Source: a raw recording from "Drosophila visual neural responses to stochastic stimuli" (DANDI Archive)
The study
The authors altered ion channel expression in single cell types of the fly motion-detection circuit and asked how the timing of their signals affects the speed tuning of the direction-selective cells T4 (light edges) and T5 (dark edges).

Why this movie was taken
It is one recording of many, not chosen for what it shows. Its label suggests a genetic control: Mi1 driver, no manipulation. The optic lobe of a living female Drosophila was imaged by two-photon microscopy (930 nm). T4 and T5 carry GCaMP6f, brighter when calcium rises. Left: fluorescence, fixed contrast. Right: dF/F against each pixel's 25th percentile, -45.4% (black) to +570.6% (white). The clip covers 0 to 59.69 s of a longer session: 195 frames, each averaging 4 raw frames (about 0.31 s at the stated 13 Hz; the series header's 3 Hz is taken as an error), so fast changes are blurred. Smoothing 1 px, enlarged 2x; scale unknown; view may be rotated or mirrored. Frames appear already motion-corrected; 17 raw frames were moved back, leaving black parts. Sessions included sine-wave gratings, but stimuli and times here are not stored. Horizontal stripes or uniform flicker are probably stray stimulus light.

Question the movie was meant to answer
Does calcium in T4 and T5 change during visual stimulation in a control fly, and if so where and when?

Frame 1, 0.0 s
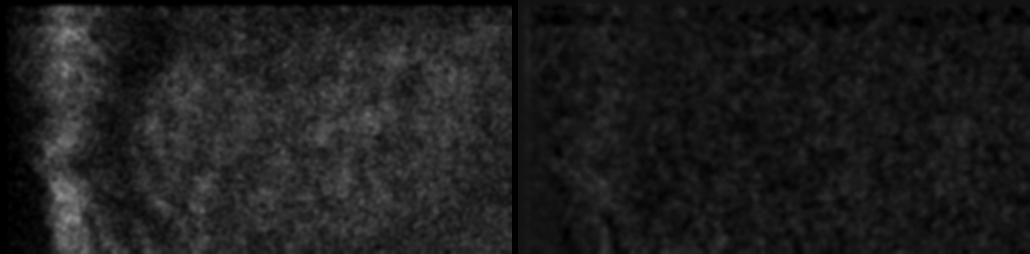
T4 and T5 are the fly's first direction-selective neurons on the light-edge and dark-edge pathways. From other work, T4 dendrites lie in the innermost medulla layer, where they compare inputs such as Mi1 with differently timed neighbours; T5 dendrites do the same in the outermost lobula layer. Each cell responds best to one of four directions and sends its axon to the matching layer of the lobula plate, where calcium entry supports transmitter release onto wide-field motion neurons. The study asks whether the electrical timing of inputs such as Mi1 sets the preferred speed. This fly apparently carries the Mi1 driver without a channel manipulation, so it should show the circuit's normal responses.

At the start the T4/T5 population is quiet: dF/F is low and nearly even, and the close-up shows only weak mottling with no group of terminals standing out. GCaMP6f's resting fluorescence still outlines the neurites, as a compact band separated by a darker gap from a broad, dimmer neuropil. The broad region is probably lobula plate terminals, and the band perhaps a dendritic layer, though this view cannot settle it. The band's brightness probably reflects dense labelled processes, since its dF/F is not raised. T4 and T5 cannot be told apart here.

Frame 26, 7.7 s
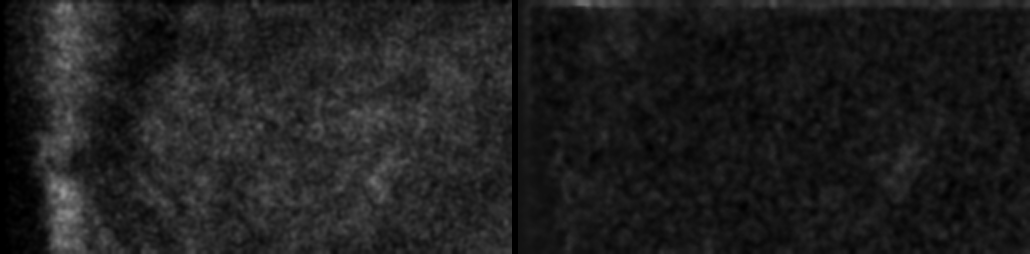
The T4/T5 population opens with a brief, widespread calcium rise, then stays quiet until a small patch of terminals brightens at the end. At 0.3 s the compact band and the broad neuropil both rise slightly, by about 20 to 30% in the band, with no sideways shift of the tissue that would explain it. By 0.6 to 1.2 s what remains is a weak, diffuse signal in the neuropil farthest from the band, and this is gone by about 2 s. These cells were probably finishing or starting a response to something that moved or changed on the screen, although a brief change in collected light could add to a rise this widespread.

After several quiet seconds, a small patch toward the far side of the neuropil brightens at 7.7 s, in both the fluorescence and dF/F, while the band shows no matching rise. If this neuropil is the lobula plate, the patch probably reflects calcium entering the terminals of a few neighbouring cells. The lobula plate is known to be retinotopic, so a cluster could mean drive from a small part of the visual field; spontaneous activity is also possible. Slight tissue movement could contribute, since the bright rim in dF/F is probably a registration effect.

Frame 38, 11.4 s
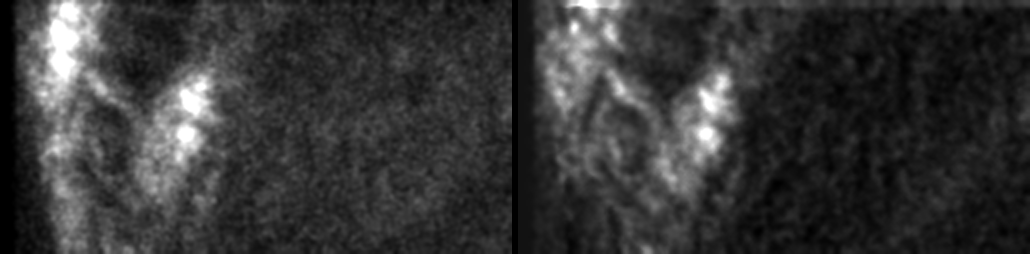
T4/T5 cells respond weakly in scattered groups for about 3 s, then strongly on the side of the neuropil facing the gap. The 7.7 s patch grows by 8.9 s into a long oblique strip, so it was more likely the start of a larger response than isolated activity. A middle cluster joins and peaks near 10.2 s as discrete puncta, probably individual terminals, and puncta nearer the gap peak at about 10.5 s. This weak activity therefore steps inward, from far to near.

The compact band takes part from the start. Calcium rises first at the end with the constriction, by about 40% at 8.3 s, and then moves along the band to the opposite end, which reaches about 70% at 10.5 s as the first end quiets. Tissue movement is too small to produce this, so a stimulus is probably crossing the retinotopic columns whose dendrites lie along the band.

By 11.4 s the strong response has begun: the gap-facing terminals, a thin neurite crossing the gap and the band's far end all light up, with dF/F near 180% in the band, while the rest of the neuropil is quiet. This favours dendrites in the band and terminals in the lobula plate, with calcium rising in both compartments, possibly of the same cells. T4 and T5 remain inseparable here.

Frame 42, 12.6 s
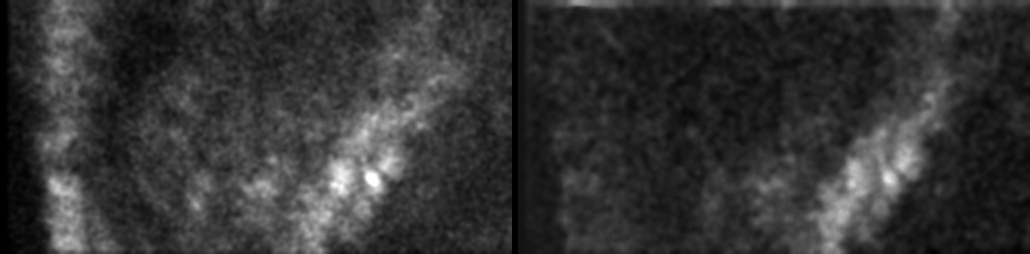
T4/T5 activity now sweeps outward through the neuropil as one moving front, from the gap-facing side toward the far side. Active terminals slide along the gap-facing edge at 11.7 s, lie further in at 12.0 s beside a second, overlapping group, and by 12.3 to 12.6 s form an oblique strip dotted with puncta well across the neuropil. The front covers ground at a nearly steady rate. That is what a moving edge or bar would produce as it drives successive retinotopic columns; a switch between direction subtypes in different layers would be expected to jump instead. The same outward sweep occurs at this point in recordings from four other control flies, so it is very probably driven by a shared visual stimulus.

The compact band peaks along its whole length at 11.7 s, with calcium about three times its resting level, then stays active longest at the constriction end and is nearly quiet by 12.6 s. It is active only while the front lies on the gap-facing side. If the band holds dendrites, those in view probably serve the same columns as the gap-facing terminals, and the dendrites feeding the far strip lie out of view. GCaMP6f decay and frame averaging would widen the front.

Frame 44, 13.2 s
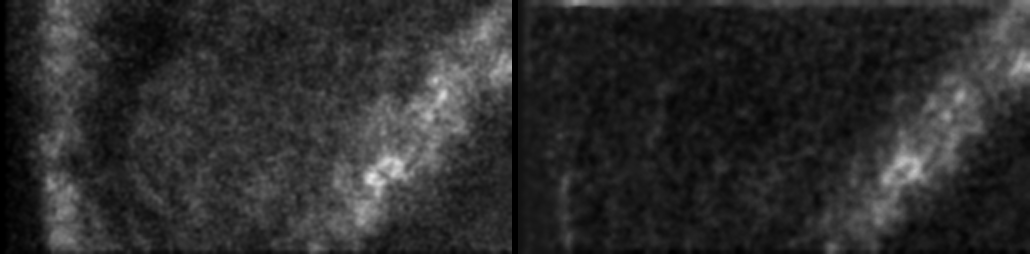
The front of T4/T5 activity has reached the far part of the neuropil and keeps moving outward. At 12.9 s a few neighbouring terminals near the middle of the strip reach the top of the dF/F scale, while the last spots nearer the gap fade. By 13.2 s that cluster has dimmed sharply to a ring of moderate signal and the strip's end nearest the band has weakened, but terminals toward the opposite end, where it leaves the view, have lit up.

Because the lobula plate is retinotopic, this progression probably reflects a moving feature driving successive columns of one direction subtype, continuing the sweep that began beside the gap. Calcium falls quickly once each column's drive passes, about as fast as GCaMP6f and this averaging can report. Slight tissue movement may contribute to the dimming.

The compact band remains quiet, its thin dF/F line probably being a motion edge. This fits dendrites that belong to columns the feature has already passed.

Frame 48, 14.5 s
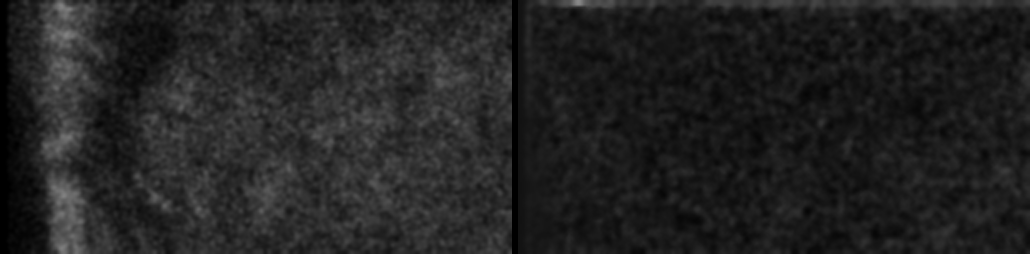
T4/T5 activity now ends as the travelling front leaves the view. Calcium falls along most of the far strip between 13.2 and 13.8 s, while a small group of terminals at the end farthest from the band, where the strip leaves the view, stays bright through 13.8 s. That group is nearly gone at 14.2 s, and by 14.5 s dF/F is flat across the neuropil.

The late focus completes the outward progression, as expected if a moving feature reached the last visible columns, though longer-lasting drive there would look similar. Each part of the neuropil was active for only a short time. The decay over a few hundred milliseconds probably combines calcium clearance with GCaMP6f's own kinetics. The silence suggests that motion stopped or left the visual field sampled here.

The band keeps only its resting fluorescence, so the whole population has returned to baseline without visible lingering calcium.

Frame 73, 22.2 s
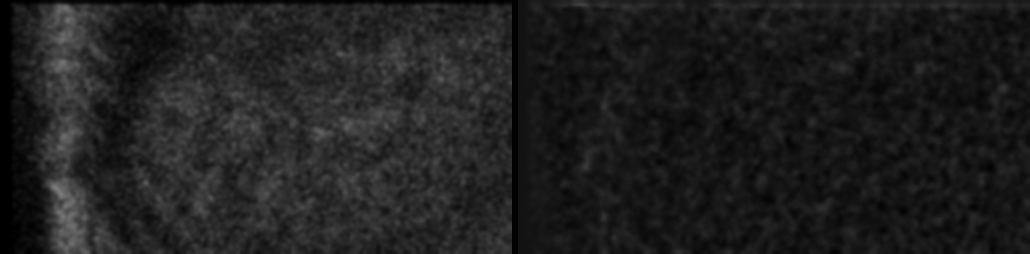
The T4/T5 population stays at rest for nearly 8 s, with no group of terminals or stretch of the band showing a calcium rise that stands out from noise. dF/F remains low and even across the neuropil, and resting GCaMP6f fluorescence still outlines the same structures. The small changes in the band and the faint dF/F line along its edge at 22.2 s probably reflect slight tissue movement rather than dendritic calcium.

This long silence, with no rebound or slow tail, suggests that the earlier sequence depended on visual drive and that these cells have little spontaneous activity in view, which makes a spontaneous origin for the 7.7 s patch less likely. The likeliest cause is a pause or a stationary screen, but motion outside the sampled visual field, or too weak to drive these cells, would look the same.

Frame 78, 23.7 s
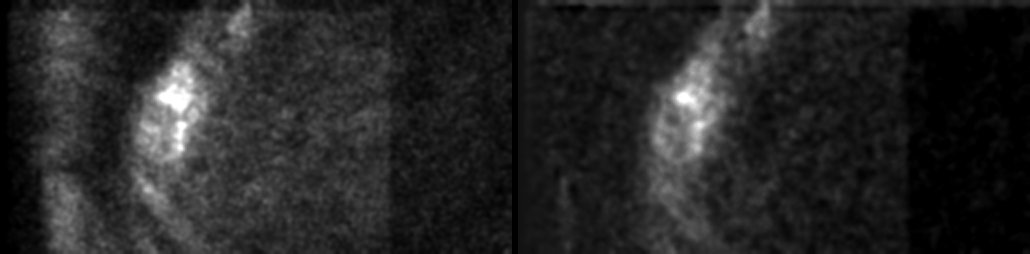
T4/T5 cells respond again after about 8 s of rest, beginning at the side of the neuropil facing the gap. From 22.5 to 23.1 s, only faint calcium rises appear, in two small terminal groups where the neuropil leaves the view. A thin stretch along the gap-facing edge lights up at 23.4 s, and by 23.7 s a dense cluster of terminals there is bright, with weaker signal further along.

This is where the strong response began at 11.4 s, so a feature is probably again entering the same retinotopic columns and driving the same direction subtype, though a stronger stimulus recruiting more terminals could look similar.

One thing differs: the compact band stays at baseline, whereas it rose several-fold at 11.4 s. T4 and T5 are known to keep their dendrites in different places, T4 in the medulla and T5 in the lobula, and to prefer light and dark edges respectively (PMC10673857). A quiet band with strongly active terminals may therefore mean that this edge has the opposite contrast and drives the type whose dendrites are not in view. A shifted raw frame darkens the neuropil farthest from the band and contributes a little to the band's dimming.

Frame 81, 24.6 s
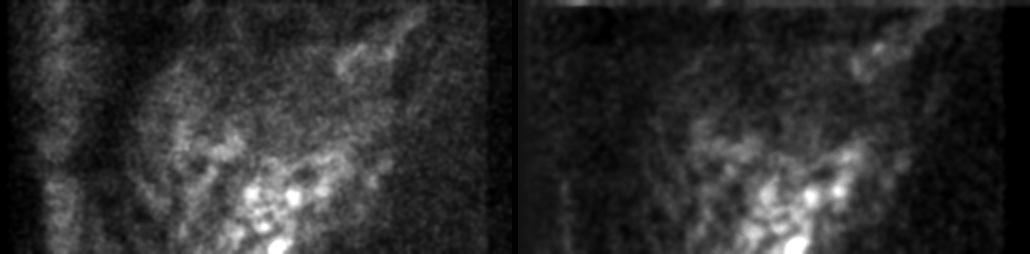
T4/T5 activity sweeps outward again from the gap-facing side, at about the pace of the first sweep. At 24.0 s the brightest terminals form a jagged group just inside the gap-facing edge. That group thins to a few puncta by 24.3 s as a second, roughly parallel strip lights up beyond it. By 24.6 s the strongest calcium is in dense puncta farther from the gap, where the neuropil leaves the view, and the first terminals to respond are faint.

The steady advance and the similar set of terminals suggest that a moving feature is again crossing the retinotopic columns of one direction subtype, rather than motion changing direction. Parallel strips in one frame probably reflect how far the front moves while four raw frames are averaged, with the decay of GCaMP6f.

Large motion corrections hide part of the far neuropil at 24.0 and 24.3 s, so the front's outer edge is uncertain there. The compact band still shows no calcium rise in the parts not lost, although the front has crossed the gap-facing columns, where the band responded strongly in the first sweep.

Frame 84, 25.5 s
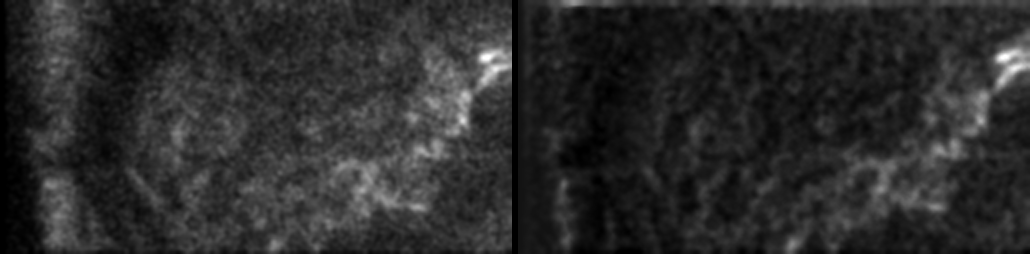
The outward sweep of T4/T5 activity reaches the far edge of the neuropil and narrows to a thin line of terminals. The dense puncta of 24.6 s dim sharply within one averaged frame, while a broader group just beyond them brightens at 24.9 s. By 25.2 s this group is fading to a ring, and weaker signal runs along the far margin to a new bright spot where it leaves the view. By 25.5 s that end is strongest, with fine bright threads that could be axon branches as well as terminals.

This continues the progression along retinotopic columns, ending where the first sweep ended, so the same moving feature and direction subtype can explain the whole sequence. The ring's dark centre may be an unlabelled profile, such as a wide-field neuron's dendrite. Tissue movement in depth could still exaggerate the steps. The compact band remains without a clear calcium rise, its faint edge line probably being motion.

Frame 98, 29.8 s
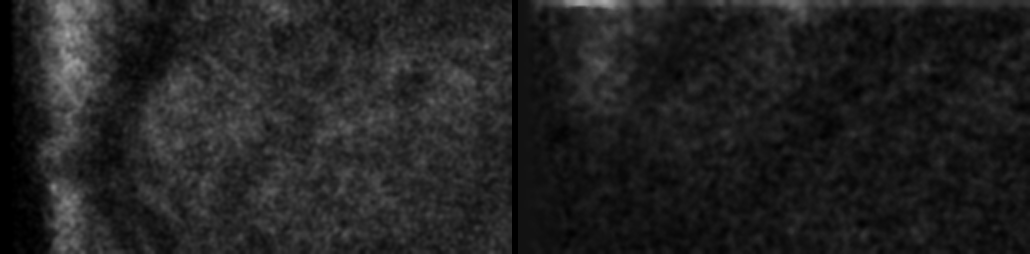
T4/T5 terminals end their second sweep at the far edge, and then a slower, weaker calcium rise begins elsewhere. The row of terminals where the far strip leaves the view peaks at 25.8 s, dims at 26.2 s and leaves only a trace by 27.1 s, the same exit as in the first sweep. The repeat fits a recurring motion stimulus.

From about 27 s two other places brighten. A patch at the neuropil's edge of view, strongest near 28.0 s, lasts until about 29.8 s and could be terminals just out of sight, though fluorescence there is easily changed by small shifts of the edge. At the same time the end of the compact band farthest from the constriction rises: about 30% at 28.3 s, then 35% over a longer stretch at 29.8 s, spreading toward the constriction.

The tissue barely shifts while the band brightens and the rise remains after shifts are corrected, so it is probably dendritic calcium moving along retinotopic columns. Its slow pace, seconds rather than tenths of a second, sets it apart from the strong responses; slow or weak motion along the band's axis could cause it.

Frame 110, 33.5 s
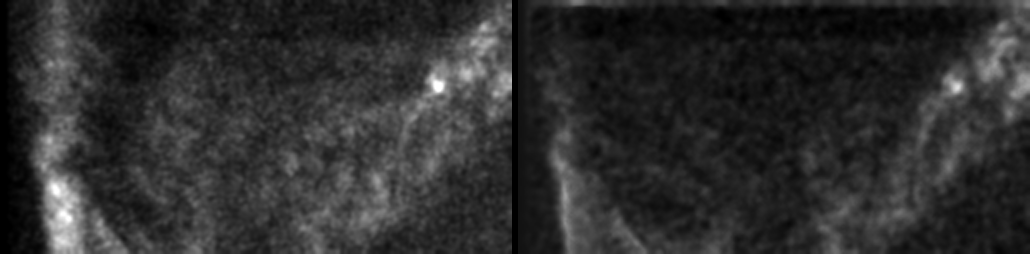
T4/T5 terminals stay quiet for about 3 s while weak calcium lingers in the compact band, and then a third strong response begins. From 29.8 to 32.9 s the band's rise, about 20 to 35%, drifts slowly from the end farthest from the constriction toward the constriction itself, so the population is not fully at rest. It is probably dendritic calcium, since the tissue hardly moves in this time.

At 32.9 s a faint rise appears where the far neuropil leaves the view. By 33.2 to 33.5 s a cluster of terminals there is bright, with one intense punctum and weaker signal along an oblique strip that includes a thin, axon-like process. Motion drive has probably reached the columns that earlier sweeps reached last.

At 33.2 s the constriction end of the band also jumps, to about 75% and then 95% at 33.5 s, with thin neurites angling into the gap brightening beside it. A tissue shift adds the line along the band's outer edge, but the rise survives correction for that shift, so dendrites and terminals are both being driven, though in different parts of the view. At 8.3 s the band likewise brightened first at this end.

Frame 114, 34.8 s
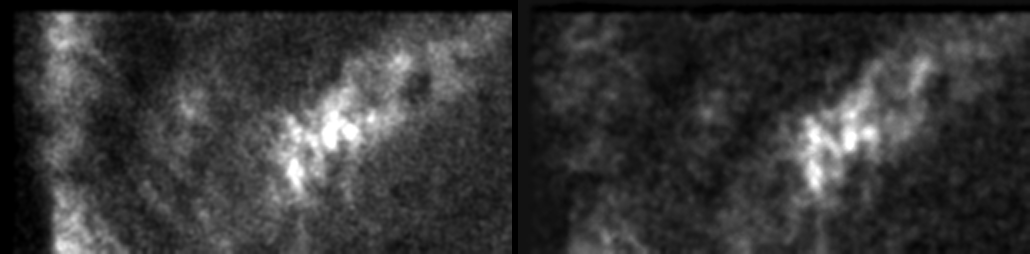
T4/T5 activity now sweeps inward, from the far edge toward the gap. By 33.8 s a dense row of terminals is strongly active, and at 34.2 s calcium peaks at its advancing end. Beaded puncta, probably single terminals or small groups, lie further along by 34.5 s, and by 34.8 s the strongest calcium is there while the starting end has dimmed.

This probably reflects a moving feature driving retinotopic columns in turn, now in the opposite direction to the sweeps at about 12 and 24 s. The active terminals are mostly different ones: they form a curved row lying beside the row used by the outward sweeps, with little overlap. That is what two opposite direction subtypes ending in adjacent lobula plate layers would show; in other work, front-to-back and back-to-front cells end in neighbouring layers (PMC5582866). Movement in depth could blur the boundary.

Calcium in the compact band also travels, leaving the constriction end, about 95% at 33.5 s and 25% by 34.5 s, as the opposite end climbs to about 55% by 34.8 s. The dark profile bordered by active terminals remains unidentified.

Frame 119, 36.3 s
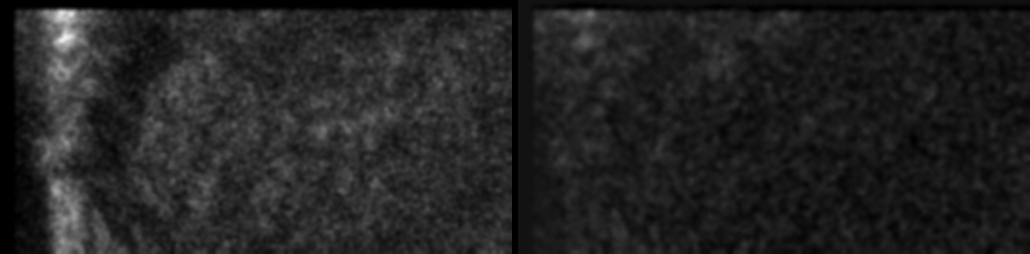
The inward sweep of T4/T5 activity reaches the gap-facing side and ends there, with a strong response in the compact band. By 35.1 s the outer strip is fading and calcium is concentrated in a middle cluster of puncta. By 35.4 s that cluster has weakened while scattered terminals nearer the gap brighten; they are dim at 35.7 s and quiet by 36.3 s. The order is the reverse of the sweeps at about 12 and 24 s, as expected if the feature on the screen now moves the other way.

In the band, calcium is strongest at the constriction end at 35.1 s, fills the whole length at about 150% by 35.4 s, and lingers at the opposite end, still weakly visible at 36.3 s. Thin neurites in the gap rise with it. As in the first sweep, the band is strongly active just when the front lies on the gap-facing side, which strengthens the idea that it holds dendrites serving those columns. It stayed quiet when a front passed the same columns at 23.7 s, so it probably contains only one of the two cell types, and this edge, like the first, has the contrast that type prefers.

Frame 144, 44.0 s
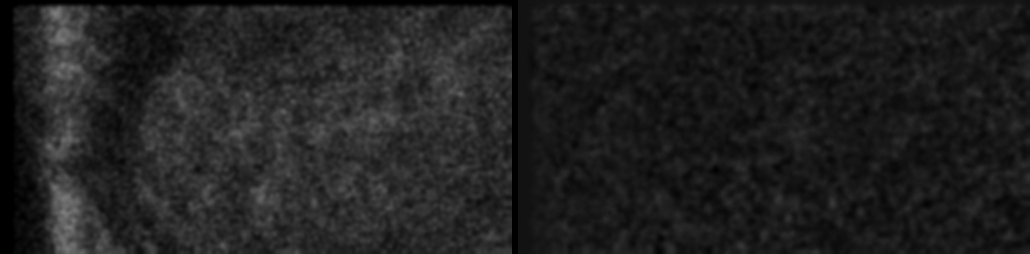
T4/T5 cells return to rest for nearly 8 s, except for two small, local calcium rises in the broad neuropil. The compact band's weak signal at the end away from the constriction falls from about 60% at 36.3 s to near baseline by 38 s, so dendritic calcium there probably clears about a second after the terminals fall quiet.

A compact spot, faint at 37.5 s, peaks at 38.5 s in both fluorescence and dF/F and is gone by about 40 s. Its size suggests one terminal or a few neighbours. As it fades, a thin, faint streak nearer the gap rises from about 40.3 s, peaks near 41.2 s at roughly 30% and is gone by 42.2 s. The band may rise slightly with it, near the constriction.

With no front and no neighbouring recruitment, either event could be spontaneous, but their succession also fits a weak or very local stimulus moving through the visual field. They temper my claim that these cells have little spontaneous activity. dF/F then stays low and even to 44.0 s, without rebound, which fits a pause in strong motion drive.

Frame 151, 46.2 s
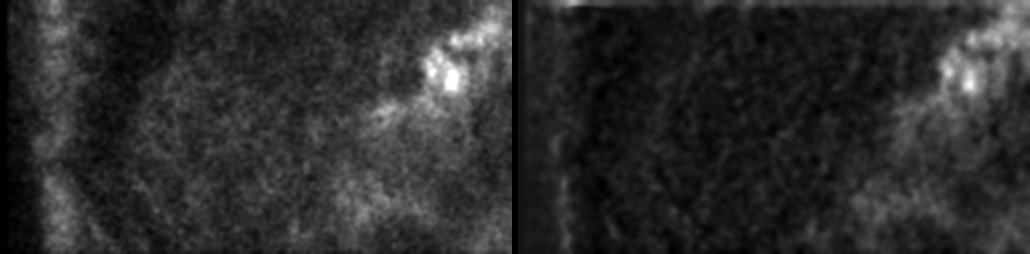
T4/T5 cells begin a fourth response after resting through 44.9 s, again starting in the outer neuropil where it leaves the view. A faint calcium rise there at 45.5 s becomes an oblique strip of active terminals by 45.8 s. By 46.2 s the strip's outer part is strongest, with a bright arc of terminals, one intense punctum beside it, and a weaker tail reaching inward. This resembles the onset at 33.5 s, so probably the same direction subtype is recruited again, although the changing tissue position keeps the layer uncertain.

A second, weaker and more diffuse rise appears in another part of the outer neuropil at 45.8 s and broadens by 46.2 s. This could be the same layer responding in other retinotopic columns, a second layer, or terminals slightly out of focus.

The near layer stays quiet, and the compact band shows only a thin edge line, probably displacement, so these terminals' dendrites are again not visibly active.

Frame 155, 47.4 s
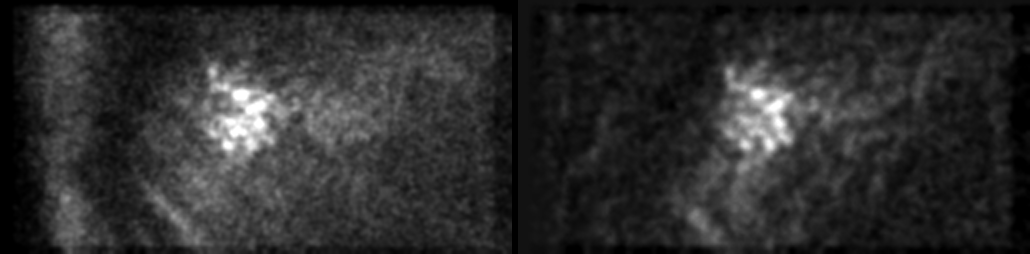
T4/T5 activity sweeps inward from the outer neuropil toward the gap in just over a second. By 46.5 s, calcium fills a long oblique line of beaded puncta. The active zone then broadens and moves inward at 46.8 s, again curving around the dark profile, and splits into two bright threads with weaker scattered terminals ahead of them at 47.1 s. By 47.4 s the outer strip is quiet and a dense cluster of puncta nearer the gap is intensely active.

The front moves at a nearly steady rate, in the same direction and through much the same terminals as the sweep of 33.5 to 35.4 s, so a feature moving the same way is probably driving the same direction subtype, column by column. The active zone moves much farther than the band does, so sideways tissue shift cannot explain the sweep; movement in depth could contribute.

The diffuse outer rise fades as the line of puncta forms, perhaps other terminals briefly active. A thin neurite along the gap-facing edge looks brighter by 47.4 s, possibly an axon, though tissue shift contributes. The compact band shows no clear calcium rise.

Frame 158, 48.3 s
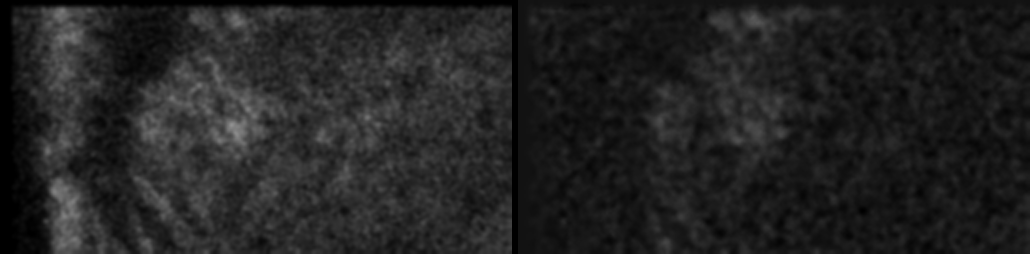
T4/T5 activity reaches the gap-facing side of the neuropil and fades over about a second. By 47.7 s the dense cluster has thinned to a ring of terminals around a dark centre, while new puncta light up where the neuropil leaves the view. The ring dims sharply by 48.0 s, but those puncta outlast it and are themselves fading by 48.3 s. The drive is probably leaving through neighbouring retinotopic columns, although tissue displacement could have brought the puncta into view. Along the gap-facing edge itself, terminals show only a faint, diffuse rise at 48.0 to 48.3 s, weaker than in the previous inward sweep.

The compact band does not respond as the front arrives, unlike at 35.4 s, when it rose by about 150%. It was also quiet in the sweep at 24 s. Strong band responses have thus come with every other sweep, for both directions of travel, which fits light and dark edges shown in turn, with the band holding the dendrites of only T4 or only T5. The contrast of the stimulus is not recorded, so this remains an inference.

Thin neurites angling into the gap stay visible as their dF/F falls, so they are probably resting axons, partly brightened by displacement at 47.4 to 47.7 s.

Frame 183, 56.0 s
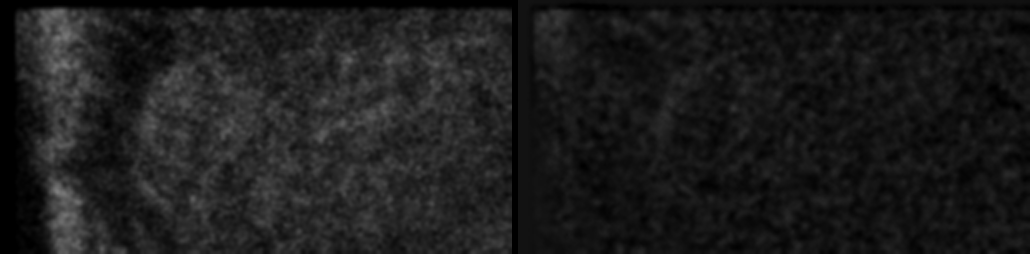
T4/T5 cells finish their fourth response and return to rest. By 49.5 s the near layer's diffuse calcium rise has gone, leaving a weak, patchy signal in the far neuropil, slightly raised in both fluorescence and dF/F along an oblique stretch. It could be the last calcium in a far layer, which would mean the episode did not end simply near the gap, but it is faint enough that tissue displacement may explain it. By 50.8 s dF/F is low and even, and it stays so through 54.8 s.

Four episodes have now ended in a return to baseline without a visible rebound, which fits bouts of motion separated by pauses, although the stimulus is unknown and the intervals are not equal.

At 56.0 s a faint arc follows the neuropil edge facing the gap, and one end of the compact band rises slightly. Near-layer terminals and band dendrites may be starting to respond together, but a thin edge signal is also what displacement produces, so this is not yet a clear fifth response.

